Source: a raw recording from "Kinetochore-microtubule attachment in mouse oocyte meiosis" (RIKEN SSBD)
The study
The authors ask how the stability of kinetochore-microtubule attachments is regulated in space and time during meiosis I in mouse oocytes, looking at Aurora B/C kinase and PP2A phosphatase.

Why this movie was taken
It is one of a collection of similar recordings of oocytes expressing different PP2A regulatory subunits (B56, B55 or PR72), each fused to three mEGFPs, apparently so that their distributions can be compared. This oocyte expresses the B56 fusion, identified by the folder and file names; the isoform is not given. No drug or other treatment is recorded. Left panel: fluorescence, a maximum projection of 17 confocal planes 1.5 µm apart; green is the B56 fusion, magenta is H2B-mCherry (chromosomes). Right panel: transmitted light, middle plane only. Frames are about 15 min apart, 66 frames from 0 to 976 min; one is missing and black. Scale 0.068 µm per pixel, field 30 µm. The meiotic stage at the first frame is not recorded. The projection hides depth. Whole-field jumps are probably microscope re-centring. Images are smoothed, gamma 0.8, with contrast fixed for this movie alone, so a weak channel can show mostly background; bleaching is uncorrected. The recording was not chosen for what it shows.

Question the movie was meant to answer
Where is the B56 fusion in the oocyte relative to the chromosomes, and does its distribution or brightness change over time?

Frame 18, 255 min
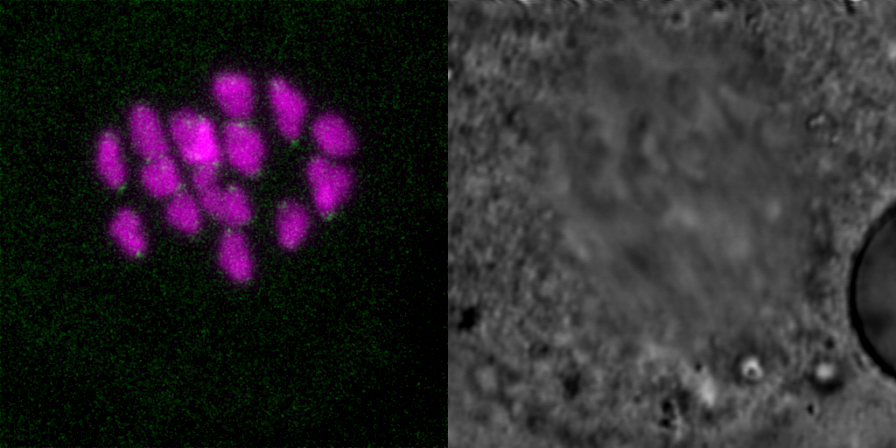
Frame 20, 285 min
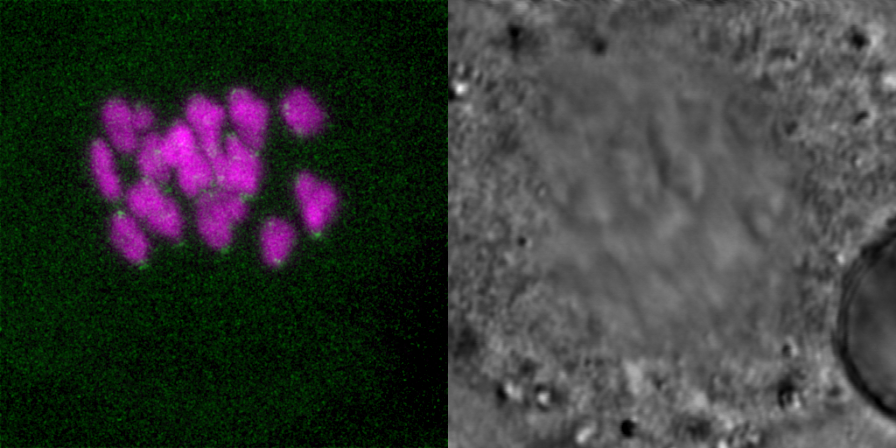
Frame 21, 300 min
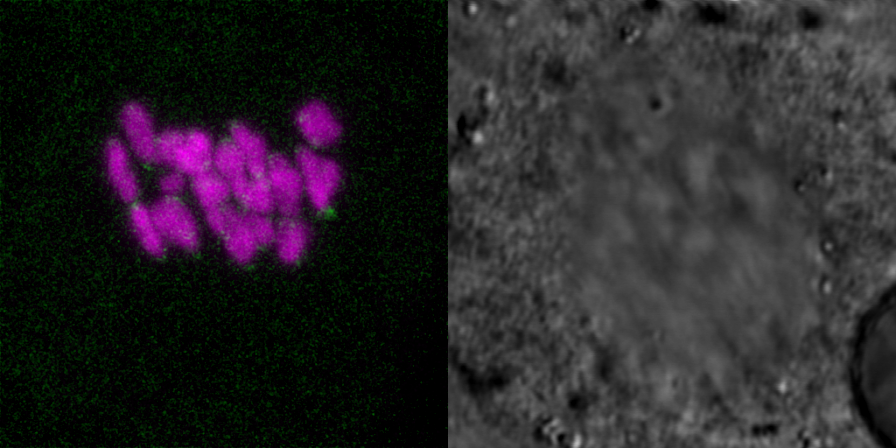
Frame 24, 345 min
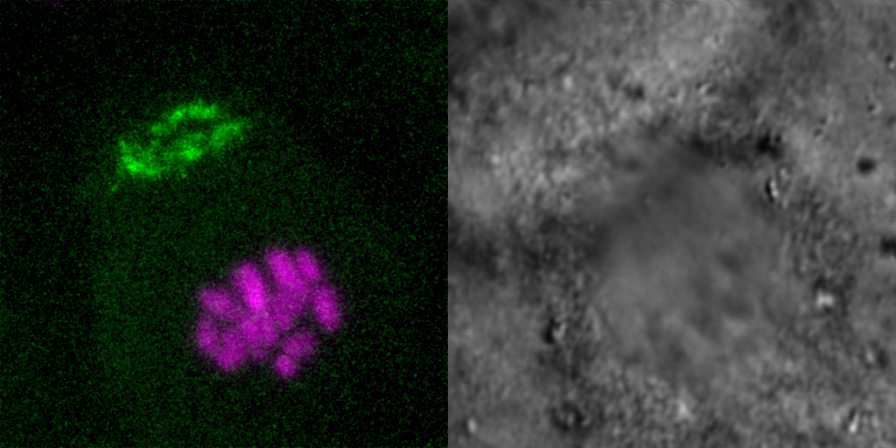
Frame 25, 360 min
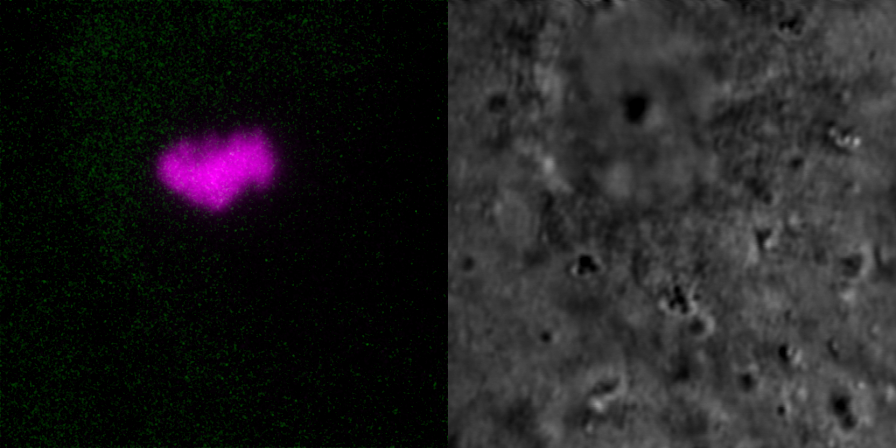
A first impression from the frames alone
B56 goes from bivalent tips to a bright spindle-midzone ring within one 15 min interval at anaphase I. Seen: at 330 min B56 foci sit on and beside bivalents. At 345 min, under similar illumination, the chromosomes in view carry none, and the brightest B56 of the movie is a beaded ring about 9 µm wide with no chromatin in it, about 13 µm from the visible set. A trace of H2B lies about as far away on the other side. Known: Aurora B moves to the central spindle at anaphase in other cells, and KIF4A can recruit PP2A-B56 there. Inference: B56 switches recruiter as CDK1 falls and may oppose Aurora B/C at the midzone, as it does at kinetochores. The ring's signal far exceeds what the tip foci held, so it must draw mostly on the diffuse pool rather than on transfer from kinetochores.

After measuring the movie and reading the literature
Phosphatase subunit appears mid-spindle at anaphase
In two of four mouse eggs labelled as carrying a tagged B56 phosphatase subunit, a bright chromosome-free signal appeared midway between the separating chromosome sets in the first meiotic division; in one of the two it followed faint dots on the chromosomes.

What could not be tested comes first. No microtubule, PRC1, KIF4A or Aurora marker was imaged and nothing was perturbed or photobleached, so 'midzone' is inferred from position and the recruiter switch is untested. The general claim fails its count: the midzone signal is in 2 of 4 oocytes labelled B56, and foci followed by midzone in 1 of 4.

PP2A-B56 helps to stabilise kinetochore-microtubule attachments in mouse oocyte meiosis I, and the source abstract describes its progressive recruitment to kinetochores. In L9, small foci sit on and beside bivalents before anaphase. One frame later an elliptical ring of 10.3 x 4.6 µm has appeared. It contains no H2B and lies 13.0 µm from the visible set and 12.7 µm from an H2B trace almost directly opposite. Green on the chromosomes is no higher than around them (4.6 against 5.0), but the frame is dimmer and holds one set, and a lax threshold leaves a residue, so complete loss is not shown.

The ring holds 5.6-7.7 times the earlier focal signal with a shell background, or 2.5-4.6 times with a narrow one. Maximum projections do not add up, so these are rough. Projection cannot create a bright chromatin-free structure, but can flatten a tilted disc into a ring.

L15 is the best repeat. With few or no detectable foci beforehand, it gains 26 chromatin-free patches between the sets within one interval, and a bright ball follows. That fits central-spindle bundles maturing into a midbody, the course PRC1 and MKLP1 take in mouse oocytes. In L9 a compact body near the polar body fits too. L15 also favours, from one oocyte, a diffuse rather than kinetochore source.

L3 passes through anaphase with no midzone signal; L2 shows none in the frames that survive. Both look patchily cytoplasmic. Isoform is unrecorded, so construct, dose or failed expression could explain this. B55 shows none in 1 of 1. The PR72 oocyte had not reached anaphase in the frames viewed.

The nearest paper opened shows B56 going to the central spindle in anaphase I in C. elegans oocytes through BUB-1. A 2014 title places KIF4A and PP2A-B56 at the mitotic central spindle, and a review proposes redirection from BubR1 to KIF4A in anaphase. What is left is the mouse oocyte case, in two oocytes. I found it in no paper I opened, but the source's full text and Figure S3 were unavailable.

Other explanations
1. Isoform or dose difference: only some B56 constructs, or only well-expressed protein, load the midzone. About 75% as the reason for the 2 of 4 split, and compatible with the main explanation. L2 and L3 have a different, patchy cytoplasmic signal. Isoform is unrecorded and contrast is set per movie, so isoform, dose and failed expression cannot be separated.
2. Cortical or contractile ring rather than spindle midzone. About 8%. For: hollow outline in L9. Against: L15's disc of about 26 plaques and its later ball.
3. Overexpression or tag-driven accumulation at a dense structure (3mEGFP stickiness). About 10%. Against: 3mEGFP-B55 does not do it, but that is 1 oocyte; no mEGFP-only control was available.
4. Direct relocation of the kinetochore pool. About 20% as the main source. For: L9's foci fall as the ring appears. Against: the amount in L9 and the near-absence of foci in L15.
5. Display, projection, bleed-through or autofluorescence artefact. Under 2%. Projection could superpose structures from different depths, but the ring and patches lie where no chromatin lies in the projection, and repeat in L15. Projection can flatten a tilted disc or shell into an apparent ring, so its true 3D shape is unknown. No frames were averaged; 15-min sampling hides the transition.
6. Apparent loss from chromosomes through focus or dimming. About 35% for the statement that they carry none.

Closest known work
PMC7787666 (opened, passages), the nearest: C. elegans oocytes, meiosis I. Endogenous GFP-tagged B56 orthologues sit at the midbivalent and kinetochores in metaphase and at the central spindle in anaphase; the alpha orthologue becomes exclusively central-spindle, the gamma orthologue also stays on chromosomes. BUB-1's LxxIxE motif is required. Same: a B56 move to the anaphase I central spindle in an oocyte. Different: worm, another kinetochore geometry, endogenous protein. Left as new: the mouse oocyte case (2 of 4 oocytes), its plaques and persistence as a ball or compact body.
Bastos, Cundell and Barr 2014 (not opened; title seen in the reference list of PMC6398977): KIF4A and PP2A-B56 form a feedback loop opposing Aurora B at the anaphase central spindle. Same location and proposed role; cultured mitotic cells (established knowledge).
PMC12357305 (opened, passages): in anaphase KIF4A's motif may redirect PP2A-B56 once BubR1 has left; the same switch the first reader proposes.
PMC6398977 (opened, keyword passages; hits only in references; abstract): B56 isoforms divide between centromere and kinetochore in mitosis.
PMC7072534 (opened, passages): review of PP2A-B56 in mouse oocytes; no hit for midzone, central spindle or midbody.
PMC10654508 (opened, passages): mouse oocyte MKLP1 and PRC1 at the anaphase I midzone, then midbody remnants; no PP2A hit.
PMC5268449 (opened, passages): Kif4 in mouse oocytes, on microtubules and kinetochores; no B56 in the passages seen.

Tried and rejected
- Bleed-through from H2B: rejected, ring H2B is at background.
- Saturation: 2 pixels only.
- A general 'B56' behaviour: rejected, 2 of 4; L3 shows none and L2 none in its available frames.
- Ring as the general shape: rejected, L15 is a disc of patches, then a ball.
- 'No B56 on anaphase chromosomes': not established.
- One plaque per bivalent: not established, 26 then 13 patches.
- Narrow 31-pixel background underestimates the ring (49,485); shell background gives 197,181. Both are reported.
- Blob maxima in L2, L3 and L12 were checked by eye: mostly cytoplasmic texture or edge pixels. L3 frame 28 gave a 13.9 µm2 blob and frame 30 a 7.4 µm2 blob, at low contrast (2.7-3.0 times local, against 10 in L9), read as texture.

